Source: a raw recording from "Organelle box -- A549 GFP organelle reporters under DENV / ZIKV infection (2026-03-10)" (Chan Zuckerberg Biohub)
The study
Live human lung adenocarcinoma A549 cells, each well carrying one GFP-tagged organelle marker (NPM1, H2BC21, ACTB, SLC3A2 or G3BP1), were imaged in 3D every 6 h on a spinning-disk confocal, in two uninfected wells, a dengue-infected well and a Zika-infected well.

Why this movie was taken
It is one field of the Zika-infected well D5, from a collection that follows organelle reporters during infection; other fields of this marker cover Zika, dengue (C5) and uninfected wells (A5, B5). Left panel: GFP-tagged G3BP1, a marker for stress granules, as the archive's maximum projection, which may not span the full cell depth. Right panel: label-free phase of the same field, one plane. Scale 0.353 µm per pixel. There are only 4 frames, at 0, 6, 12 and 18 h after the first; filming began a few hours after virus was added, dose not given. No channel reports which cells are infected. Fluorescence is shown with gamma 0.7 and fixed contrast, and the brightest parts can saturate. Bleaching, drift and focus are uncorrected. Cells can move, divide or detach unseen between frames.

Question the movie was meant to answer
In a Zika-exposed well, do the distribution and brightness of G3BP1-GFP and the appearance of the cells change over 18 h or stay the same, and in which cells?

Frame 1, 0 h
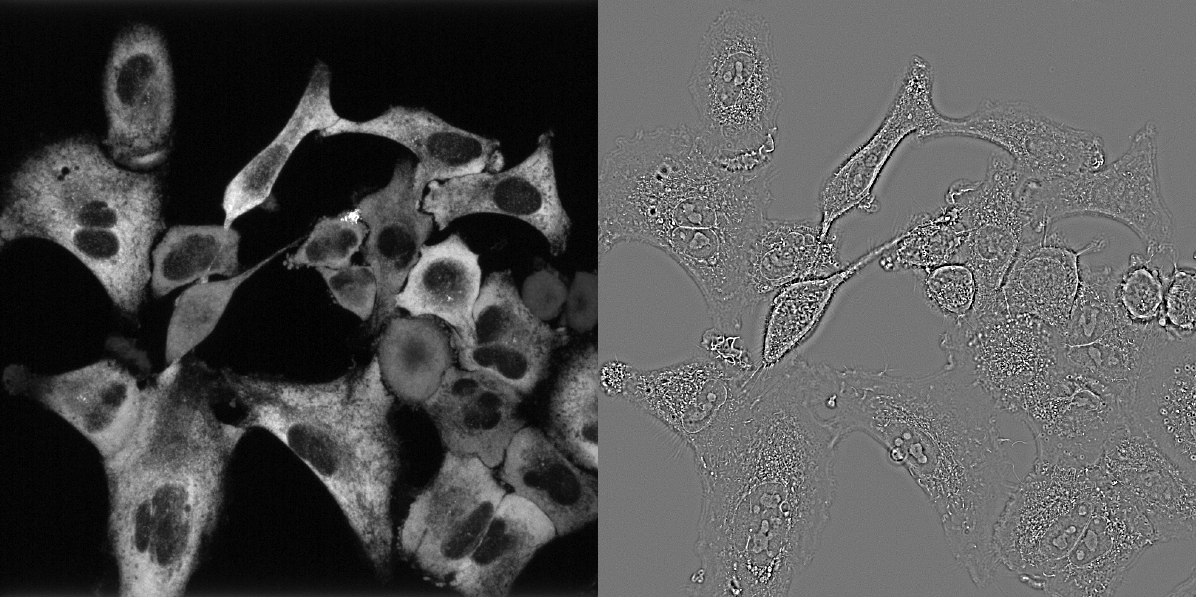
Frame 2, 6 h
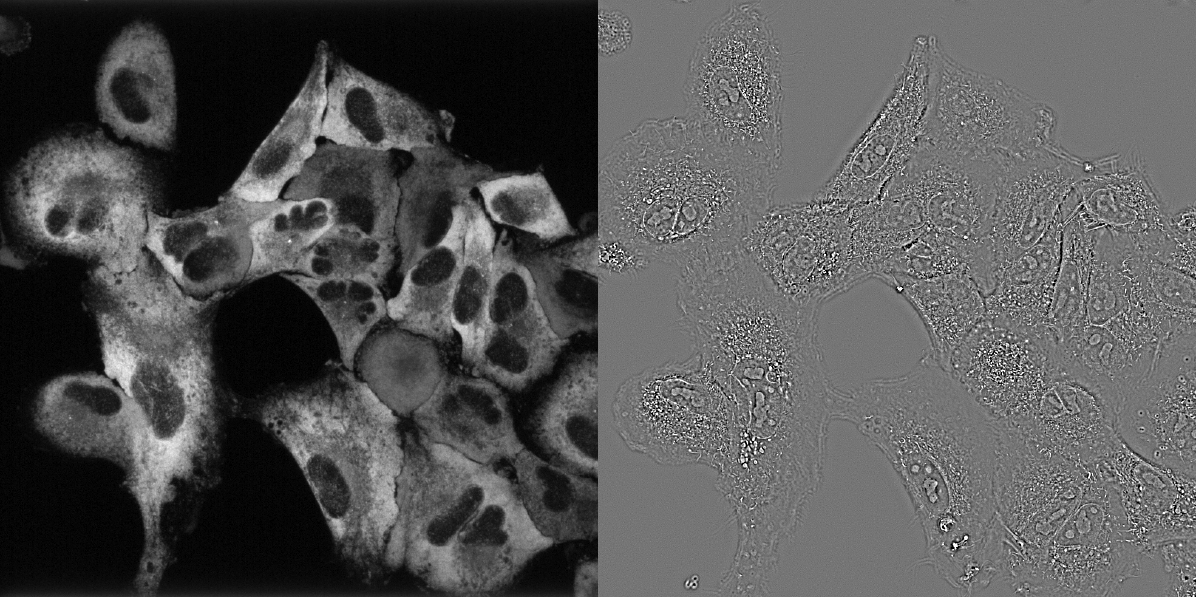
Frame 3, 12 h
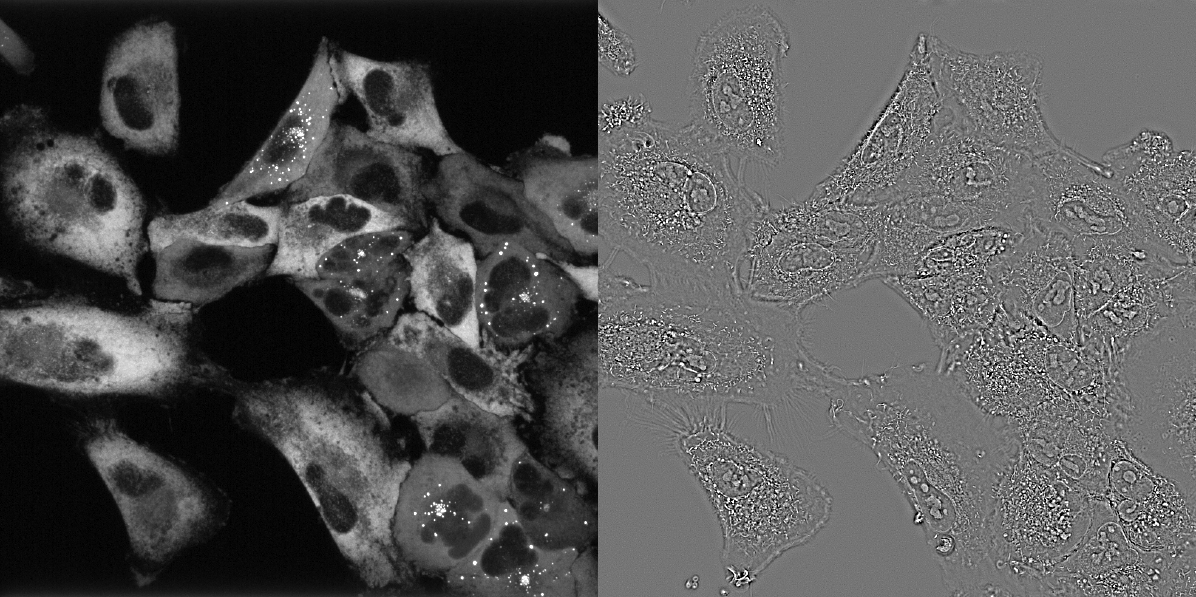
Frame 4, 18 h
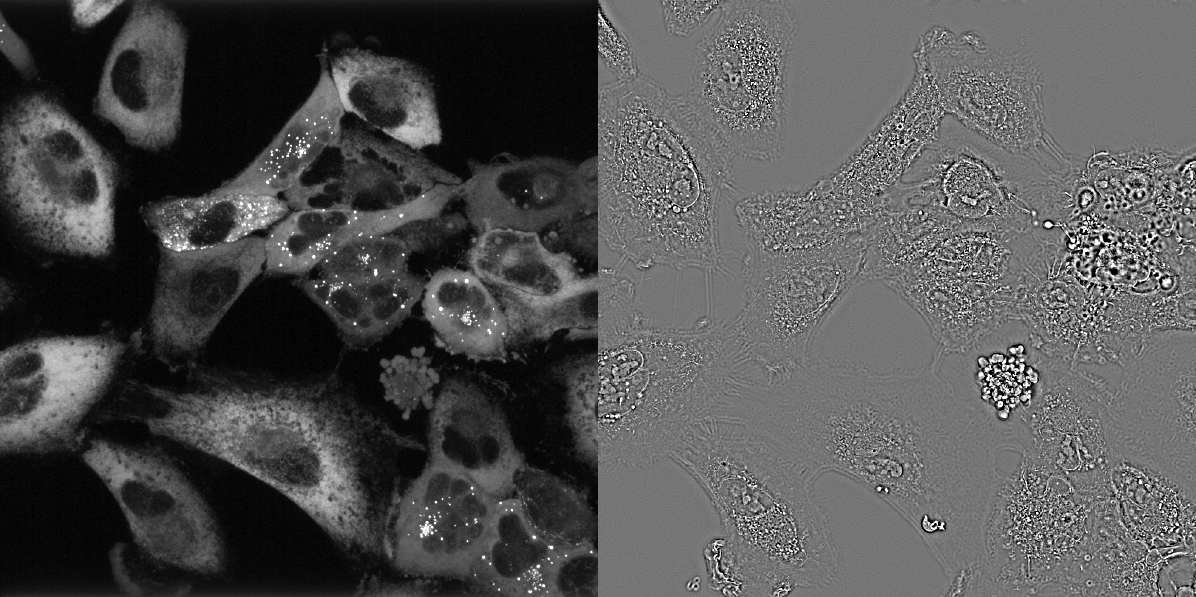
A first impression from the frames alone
Two newly converted neighbours have different condensate states: dense fine foci in bright cytoplasm and fewer, larger foci in dimmer cytoplasm. Seen: both cells were bright and nearly smooth at 12 h. At 18 h one is packed with many fine foci and keeps bright cytoplasm, while its neighbour has fewer separated foci in a dimmer background. Inference: this could be early assembly against coarsening with soluble-pool depletion, different G3BP1 concentrations, or two kinds of body (PKR-dependent stress granules and RNase L bodies). Time since onset is unknown within a 6 h interval.

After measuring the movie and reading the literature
Neighbouring Zika-exposed cells show different G3BP1 foci patterns
In one Zika-exposed field, a cell held many faint G3BP1 spots while the cell touching it held fewer, brighter spots; the two may be at different stages of ordinary granule formation, but only one of five such faint-spot cells could be linked to a later bright-spot cell, so this is not shown.

What could not be tested comes first. The frames are 6 h apart, the foci are two to three pixels and partly clipped, depth is lost in a maximum projection, and nothing marks infected cells or separates stress granules from other G3BP1 bodies. The cause of the difference is therefore untested, and the finding rests on one pair of cells.

What is seen: in touching A549 cells at 18 h, one holds 58 G3BP1 foci (9.2 per 100 um2) and the other 23 (3.6). Foci in the first are weaker above their surroundings (median 0.49 vs 0.68), at 4 of 4 detection thresholds. The gap in number is mostly weak foci and shrinks to 23 vs 19 at the strictest threshold. Foci are not measurably larger in the second cell (0.89 um in both). Its cytoplasm is dimmer than the right side of its neighbour (about 0.3 vs 0.45), but whole-cell values between foci do not agree (upper quartile 0.337 vs 0.345; median 0.266 vs 0.174). A smooth cell scored zero foci and kept its brightness.

Cells with dense fine foci recur by eye in 4 of 4 other infected fields opened, once only at the image edge, and in 0 of 1 uninfected field.

The leading explanation is time since onset, at about 45%. The count is thin. Of five fine-foci cells measured in three Zika fields, one probably became a bright-foci cell, one lost its foci, two could not be followed, and one is the cell in question. In three other followed cells, which already had foci, contrast rose and cytoplasm dimmed in 3 of 3. Against merger, foci number rose in the one probable fine-to-bright cell (18, 22, 25) and in one of the three others. Foci density and flux overlap between fine and bright cells, and contrast looks continuous. A flat cell went from 24 foci to 0 to 5, so fine or weak foci may also mark loss.

The projection could contribute directly: a taller cell shows more foci and a brighter cytoplasm, and signal outside the projected depth would look like depletion. The second cell lost about 29% of its signal while its foci hold about 5%, a clipped lower bound, so depletion into foci is not shown.

The nearest paper opened, PMC5014549, already describes small G3BP1 granules fusing into larger ones and breaking up again. PMC7008361 describes a second, small kind of body in A549. What is left is one mixed pair under Zika exposure. No paper accompanies the record.

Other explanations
1. Cell height, local expression or partial-depth projection sets the appearance (22%). For: a thicker A would show more foci and brighter cytoplasm in a maximum projection; A is bright only on one side; B's outline spread. Against: similar brightness at 12 h, and B's ROI area hardly changed (672 to 642 um2), though area does not measure height.
2. Fine foci mark dissolving or cycling (13%). For: foci vanished in 2 ZIKV_2 cells, one fine and one not; PMC5014549 reports granules breaking into smaller foci before clearance. Against: A had almost no foci at 12 h, so a full cycle would have to fit within 6 h.
3. Two kinds of body, stress granules and RNase L-dependent bodies (12%). For: A549 form small punctate RNase L bodies (PMC7008361). Against: contrast overlaps between cells. Either pattern could be the RNase L body with G3BP1 alone; no deciding test is possible here.
4. Clipping, optics or scoring alone (8%). For: foci are 2-3 px and clipped, and the number gap shrinks to 23 vs 19 at the strictest threshold. Against: contrast differs at 4 of 4 thresholds in touching cells of one frame.
Depletion of the soluble pool into foci is not shown: B's signal fell 29% while its foci hold about 5% (a clipped lower bound).

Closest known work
Nearest: PMC5014549 (opened, passages): U-2 OS GFP-G3BP1 under arsenite; small granules form first and fuse into larger ones, and disassembly goes back through small foci. Same: both appearances of G3BP1 and a known order for them. Differs: chemical stress, 20 s imaging, no virus. Left as new: only that both appearances coexist in touching Zika-exposed A549 cells.
PMC7008361 (opened, passages): A549, dsRNA gives small punctate G3BP1-positive RNase L bodies; RNase L-KO cells form stress granules. Same cell line, two morphologies. Differs: poly(I:C), genotypes rather than neighbours.
PMC5531678 (opened, passages): stress granules in 0% of ZIKV-infected Vero cells (TIAR/eIF4G, fixed). Differs in cell line, markers and result.
PMC6613768 (opened, only a methods passage returned; abstract): ZIKV disrupts arsenite granules and redistributes granule proteins.
PMC10653888 (opened, only references returned; abstract): PKR-dependent eIF2alpha phosphorylation peaks at 24 h in DENV and ZIKV.
PMC12511761 (opened, passages): initiation of stress granules, U2OS, no virus.
PMC13426940 (abstract only): adenovirus mutants give stress granules or RNase L-type bodies.
PMC8177694 (abstract only): RNase L arrest of mRNA export is heterogeneous between cells.

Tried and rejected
- First detector (difference of Gaussians) called nuclear and cell edges as foci (131 hits in B at 12 h); replaced by a two-direction curvature detector that gave 0 in a smooth cell.
- Focus size by Gaussian fit or half-height area: not usable, foci are 2-3 px and clipped.
- Global bleaching: rejected for this pair, reference cell steady. Median cell-area brightness did fall in every movie counted, 0.205 to 0.148 in main and 0.167 to 0.158 in uninfected1_3.
- DENV_8 fine spindle cell to square bright-foci cell: not used, the later cell lies nearer another neighbour.
- ZIKV_2 fine pair at 6 h to bright-foci pair at 12 h: not used, identities uncertain.
- 'No fine cell stays fine', claimed in my first version: dropped, since only 2 of 5 have any proposed fate.

